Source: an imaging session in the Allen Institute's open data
# In layer 5 of a resting mouse, contrast changes which cells fire and small movements triple the total

One might expect the output layer of visual cortex to grow steadily busier as the picture grows stronger. In this mouse it did so only up to a point. While she sat still, slowly moving stripes raised the activity of her layer 5 neurons by about half at 20% contrast, and four times that contrast added nothing. What kept changing was their identity. Some cells worked mainly on a blank grey screen, others for faint stripes, others for strong ones, and many that answered a faint pattern fell quiet when the same pattern was made strong. That was unexpected, because layer 5 has been described as preferring high contrast almost exclusively.

The total rose most when she moved. She almost never ran, but small shuffles of the wheel more than tripled the layer's activity, and the effect grew steeply over less than a tenth of a millimetre of depth.

## The cells and the experiment

Layer 5 carries much of the cortex's output. It is known to hold two main kinds of pyramidal neuron. Slender cells, commoner near the top of the layer, project to other cortical areas and the striatum. Large, thick-tufted cells, commoner lower down, project to the superior colliculus, thalamus and brainstem. The Rbp4 mouse line used here puts the calcium indicator GCaMP6f into both.

The animal was a 102-day-old female, head-fixed on a wheel, with no task. A two-photon microscope imaged primary visual cortex about 9.5 times a second at 288, 315, 352 and 372 µm below the surface. It yielded 198 active neurons, counting once those seen at several depths. These depths are shallow for layer 5 and probably cover its upper edge, where a few of the smallest "cells" may be the rising dendrites of deeper ones.

She watched striped gratings drift in eight directions, each for two seconds, with one second of grey between them. Two blocks varied contrast from 5% to 80% at a slow drift of one cycle per second (1 Hz). Two others varied drift from 1 to 15 Hz at 80% contrast. Occasional trials were blank, and six minutes of grey divided the session in half.

"Activity" below means firing inferred from calcium rises, with every cell weighted equally. It is scaled so that **1 is the population's level on the long grey screen**. Calcium imaging favours bursts and misses many single spikes, so ratios of activity are not ratios of spike rates. Visual results come from the 845 gratings during which the wheel was still, unless stated otherwise. Shading and error bars in the figures are standard errors.

The basics were ordinary. Of the 198 cells, 164 (83%) distinguished among the gratings. About 7% of cells fired detectably during a typical grating, against 5% in two seconds of grey, and a typical tuned cell answered its favourite on half of the presentations.

## 1. Faint and strong gratings recruit different cells

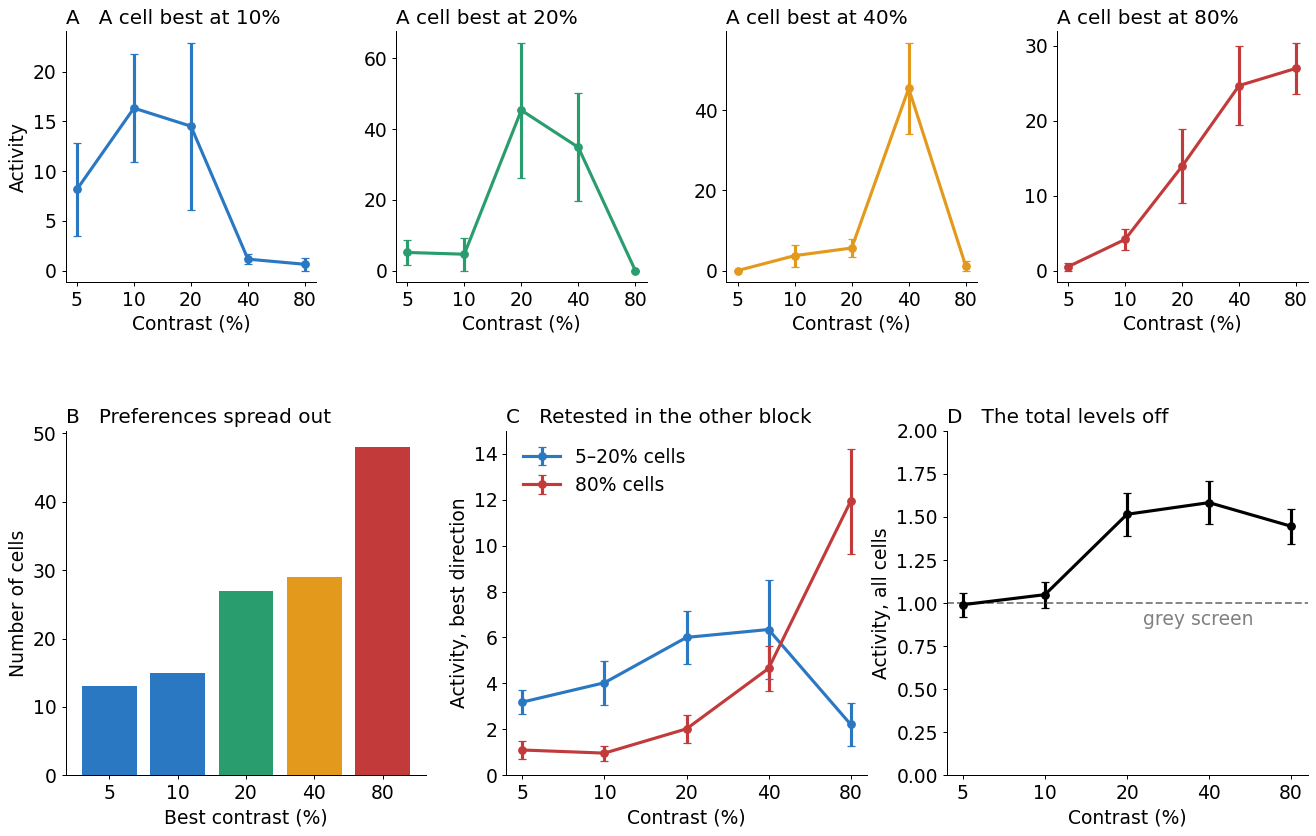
Of 132 cells tuned within the contrast blocks, only 48 responded best at 80% contrast. Another 29 peaked at 40%, and 55 (42%) peaked at 20% or less. Some, like the clear examples in panel A, responded vigorously at a middle contrast and hardly at all at the highest.

The decline was real, although a cell's exact best contrast often shifted by a step between blocks. Cells that preferred 5–20% in one block gave 6.2 to that same grating in the other block, about half an hour away, and only 2.2 to its 80% version. As a group they still responded well at 40%, so their fall came with the last doubling of contrast (panel C). Pooling all directions, 37 cells were significantly more active at 10–20% than at 80%, and 47 showed the reverse. The pattern of direction preferences across cells at 20% resembled the pattern at 80% only weakly, with a correlation of 0.10, against 0.33 and 0.39 when each contrast was compared with its own repeat.

The total therefore levelled off early. It was 1.5 at 20% contrast, 1.6 at 40% and 1.45 at 80%. At 5% it was no higher than on grey, yet the identity of the active cells gave away the direction of motion on 53% of trials, where chance is 12.5%. At 80% contrast that figure was 93%.

An earlier survey of the same mouse line, imaged at 375 µm, found layer 5 cells almost exclusively high-contrast-preferring, and very few cells in any layer tuned to middle contrasts (Millman et al., 2020, eLife). Shallower imaging does not explain the difference, since 14 of 31 tuned cells at 372 µm here preferred 20% or less. Different criteria may explain part of it, and so may this animal's stillness. When she moved, the low-contrast cells responded nearly as much to strong slow gratings as to faint ones (about 4 against 5). Only 11 strong gratings of that kind coincided with movement, so this is a hint.

The likely mechanism is inhibition that grows with contrast. The same survey found that somatostatin interneurons prefer high contrast. A sensitive pyramidal cell whose excitation saturates early would be overtaken by such inhibition, leaving the strongest stimuli to cells whose excitation keeps rising. No interneurons were recorded here.

## 2. A strong grating brings a burst and then a lull

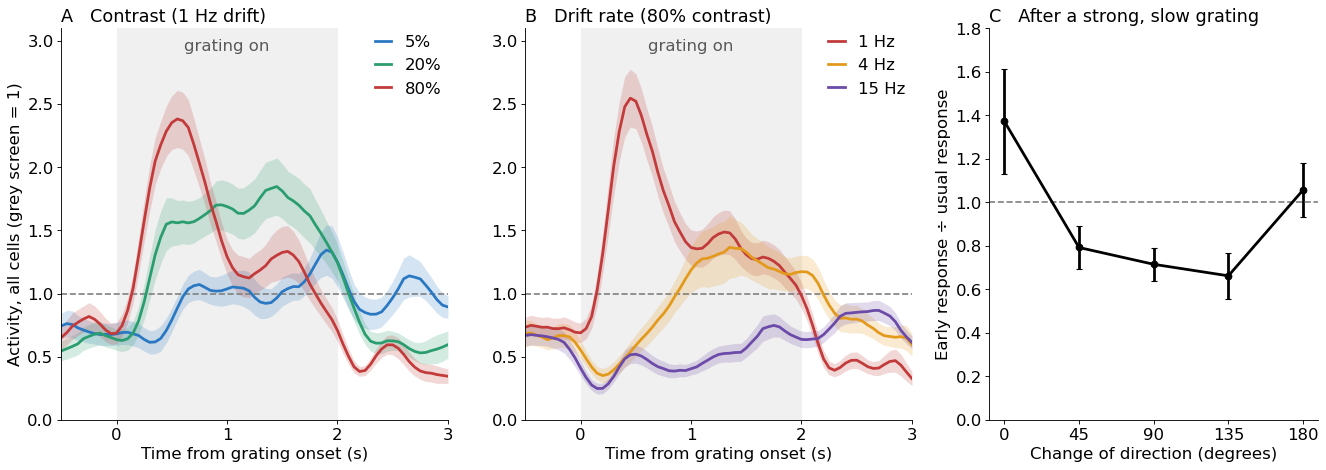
Contrast also shaped the response in time (panel A). In the first 0.7 seconds, activity rose in order with contrast, from 0.7 at 5% to 2.0 at 80%. That order did not last. In the final 0.8 seconds the response to 80% had sunk to 1.15, below the 1.7 sustained by 20% and 40% gratings.

When a strong grating ended, the population became quieter than on a plain grey screen. Activity in the following second was 0.95 after 5% contrast, 0.60 after 20% and 0.44 after 80%. The identical slow, strong grating in the drift-rate blocks left the same lull, 0.43. Responses to the disappearance itself were rare: only six cells became significantly more active when a strong, slow grating ended.

Fatigue from firing is an insufficient explanation. Cells with no detectable response to an 80% grating were also held down afterwards, to about a third of their own grey-screen level, compared with three quarters after a 5% grating. Something shared is more likely, either slow inhibition or a temporary weakening of the input from upper layers and thalamus. Anatomy offers a candidate: thick-tufted layer 5 cells make their local connections mainly onto inhibitory cells that target them in return (Bodor et al., 2025, Nature Neuroscience).

## 3. The after-effect tends to spare a repeated orientation

The lull reached into the next grating, in an unexpected way (panel C above). Adaptation usually weakens the response to a repeated stimulus most. Here a strong, slow grating weakened the response to a different one. When the stripes changed orientation, the early response was 0.72 of the usual response to that grating (247 trials). When they kept their orientation, moving the same way or in reverse, it was 1.25 (60 trials), reliably larger than after a change though not reliably above normal. Late in the grating, both responses were back near normal.

Leftover calcium in recently active cells is unlikely to be the cause, because cells silent on the preceding trial showed the same difference (0.61 against 1.06). A repeat also had the advantage after gratings of 4–15 Hz (about 1.5 against 0.95). However, the sparing after slow gratings came almost entirely from the first half of the session and was not predicted beforehand, which makes it the least secure result here.

One guess is that a grating leaves behind broad suppression together with a narrower trace of facilitation among cells that share its orientation. For a second or two, the layer would then favour the continuation of what it had just seen.

## 4. Fast motion quiets the layer, and excitation comes late

At full contrast, total activity fell steadily with drift rate: 1.6 at 1 Hz, 1.3 at 2 Hz, 1.0 at 4 Hz, 0.7 at 8 Hz and 0.5 at 15 Hz. The fastest grating thus left the layer half as active as the long grey screen did, though only a little quieter than in the gaps between gratings.

The suppression was rapid (panel B above). Within about a third of a second of the start of an 8 or 15 Hz grating, activity dropped from 0.64 to 0.22. At 15 Hz it never regained the grey-screen level while the grating lasted. At 4 Hz, activity climbed from 0.5 early in the grating to 1.25 near its end, roughly the mirror image of the response at 1 Hz. A single average over the two seconds would suggest that this grating did nothing.

The quiet population still carried information. Of 130 cells tuned in these blocks, 27 preferred 8 or 15 Hz, and direction could be read correctly on 61% of 15 Hz trials. Fast gratings also left a shallower lull than slow ones, and about 20 cells became more active when they ended, as if released.

A plausible account is that fast-acting inhibitory neurons follow rapid motion better than the excitatory pathway into layer 5 does. Inhibition would win at first, and excitation would emerge as it weakened.

## 5. Some cells prefer the grey screen

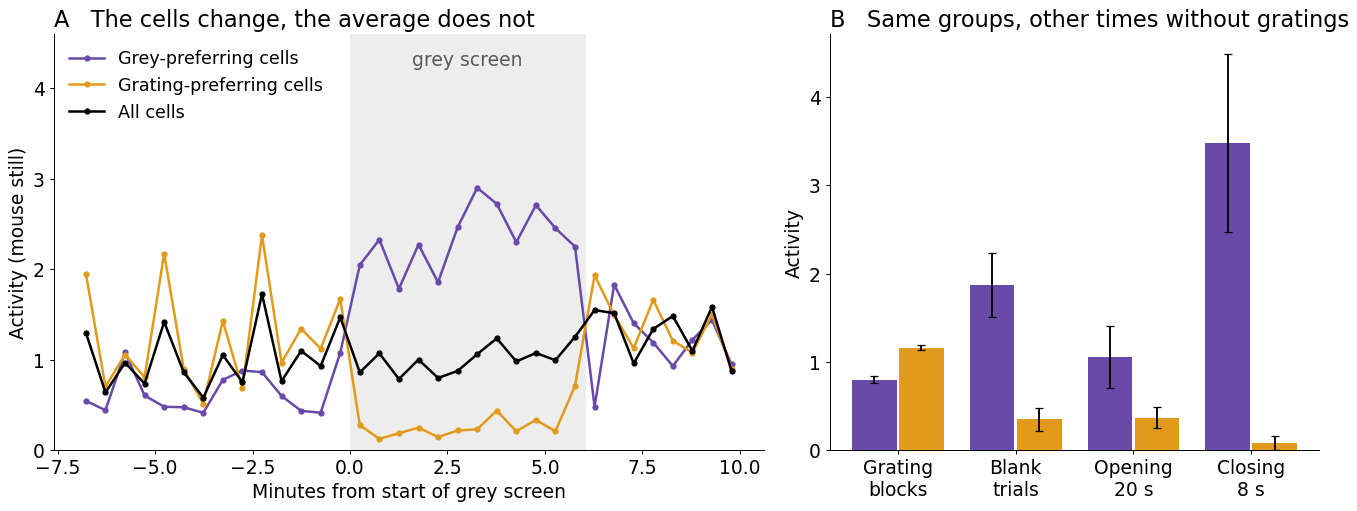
Averaged over the grating blocks, gaps included, activity in the still mouse was 0.99, the same as on grey. Bursts, lulls and suppression by fast motion cancelled. The exact match depends on this particular mix of gratings and should not be read as a set point.

Beneath the steady average, the cells changed shifts. On the long grey screen, 84 cells fell below half their activity in the grating blocks, while 35 more than doubled theirs. Judged on stretches of time not used to pick them, as in panel A, the grey-preferring cells supplied about 40% of all activity on grey and 14% during the grating blocks. They were commonest at the top of the layer, making up 13 of 40 cells at 288 µm and 22 of 158 further down.

The count is rough, since slow fluctuations made a median of 16 cells, and as many as 47, double their activity in arbitrary six-minute stretches. But the same cells preferred grey on other occasions (panel B). From 0.8 during the grating blocks, they rose to 1.9 on the blank trials scattered through the session. They reached 3.5 in the eight seconds recorded after the last grating, though only 1.1 in the twenty seconds before the first. The other group fell on all three occasions. That argues against a drift of focus or a single spell of drowsiness.

The first grating after the long grey screen cut the grey-preferring cells to 0.2 or less, and in the one-second gaps between gratings they averaged only 0.9. They are probably spontaneously active neurons that most gratings inhibit and that need more than a second to recover. Spontaneous activity here was therefore more than a faint copy of visual activity, since it leaned on different cells.

## 6. Small movements triple the layer's activity

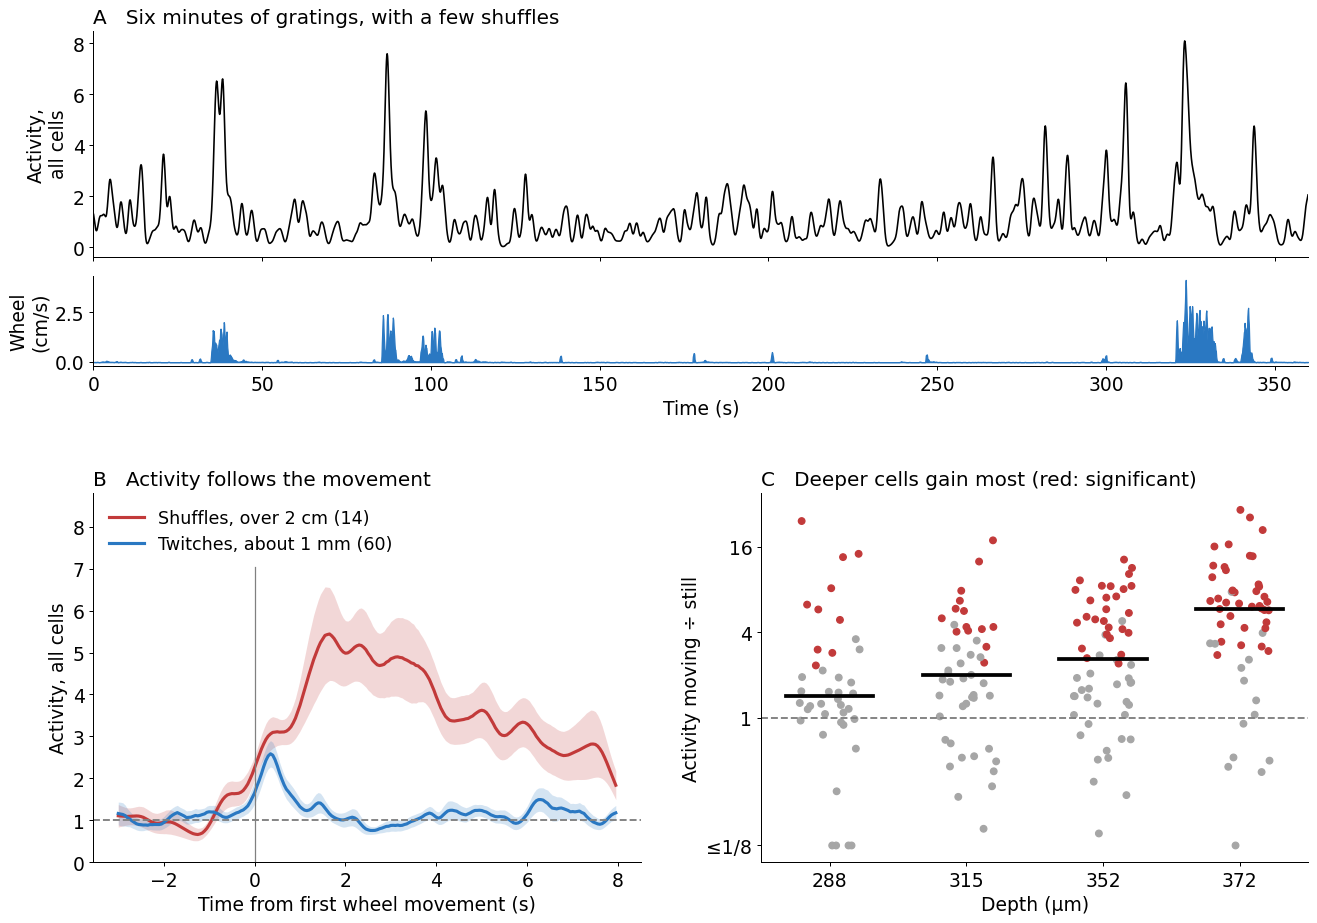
The wheel moved for only 5% of the session. It advanced a net 1.3 metres in the hour and exceeded 5 cm/s for about three seconds in all. Even so, activity during movement was 3.4 times its level in stillness. The most effective single gratings, shown to the still mouse, reached 2.5 to 3. Movement significantly raised the activity of 89 cells and lowered that of three.

Nearly all of this movement happened during the grating blocks. On the long grey screen, where she moved more gently and for only about twenty seconds, activity merely doubled. The start of a movement likewise raised it less on grey than among gratings (1.7 against 2.8), so the largest values probably reflect movement and vision together.

Very little movement was needed. Sixty isolated twitches, which typically turned the wheel by about a millimetre, lifted activity to 2.4 for half a second. Shuffles of more than two centimetres lifted it to about 5 for several seconds. In the longest bouts it fell back to about 2 after eight seconds, although the wheel was turning at least as fast. The cells seemed to register the start of an active spell more than its speed.

They gave no clear warning of it. Across 105 movements that began from rest, activity was ordinary until the last half second. A rise just before onset came from a minority of movements, at a time when the wheel was on average already trembling. The main rise followed onset, peaking after about 0.3 seconds for a twitch and 1.5 seconds for a shuffle.

Movement roughly doubled the cells' responses to their best gratings and raised activity during their worst about fourfold. Direction remained equally readable, at 77% correct in both states.

Shifting of the brain under the microscope is unlikely to account for this. Calcium signals during movement had their normal fast rise and slow decay. Dozens of cells visible at two depths changed in step at both, whereas a shift of focus should brighten one view and dim the other.

Running is known to increase visual responses in the upper layers, in a way that depends on visual context (Pakan et al., 2016, eLife). Here a large increase needed no running. Arousal signals such as acetylcholine and noradrenaline, or input from motor areas, are the probable causes. Pupil and face measurements were unavailable, so arousal, body movement and accompanying eye movements cannot be told apart.

## 7. The deepest cells gain most from movement

The median cell's activity rose 1.4-fold with movement at 288 µm, 2.0-fold at 315 µm, 2.6-fold at 352 µm and 5.8-fold at 372 µm (panel C above). The share of cells significantly activated climbed from 25% to 30%, 47% and 72%. The last step, over only 20 µm, was the largest and the only one that was reliable on its own. The deepest cells gained more than the shallowest in 17 of the 18 larger movement bouts.

The gradient appeared in both halves of the session, and among cells with clean and noisy signals alike. The background glow from surrounding fibres rose equally at the top and bottom, and discounting it more heavily left the gradient intact. Visual tuning showed no such trend, with 80–87% of cells tuned at every depth.

A change in cell type is the natural guess. Cell outlines widened from about 15 to 20 µm over the same span, as expected if thick-tufted neurons become commoner. But optical blur also grows with depth, and at any one depth large cells gained no more than small ones. If the guess is right, visual cortex's output to the midbrain and brainstem depends more on the animal's state than its output to other cortical areas does. The cells' targets were not identified, and each depth was sampled by a single plane.

## 8. Cells with no clear visual preference mostly answered to movement

Thirty-four cells did not distinguish among the gratings. About three quarters of them were activated by movement, compared with just under half of the tuned cells.

They should not be taken for a separate, non-visual class. They lay at every depth, gave weaker signals, and fired on only about a quarter as many trials as tuned cells did. At least a quarter of them showed a preference among the gratings once smaller calcium signals were counted, and others may prefer patterns that were never shown. They are probably neurons that seldom reach bursting threshold in a resting animal and cross it when she stirs. Cells that never fired could not be counted.

## What this suggests about the circuit

In this one session, upper layer 5 behaved as though it worked under strong restraint while the animal rested. Stronger or faster stimuli brought suppression along with excitation, so that much of the message lay in which cells fired and when. Movement seemed to loosen the restraint for a few seconds, most of all in the deepest cells. Inhibition is the simplest common explanation, but it remains an inference from excitatory cells in one mouse. It predicts that weakening somatostatin interneurons, or keeping the animal active, should make many of the low-contrast cells respond to strong gratings too.

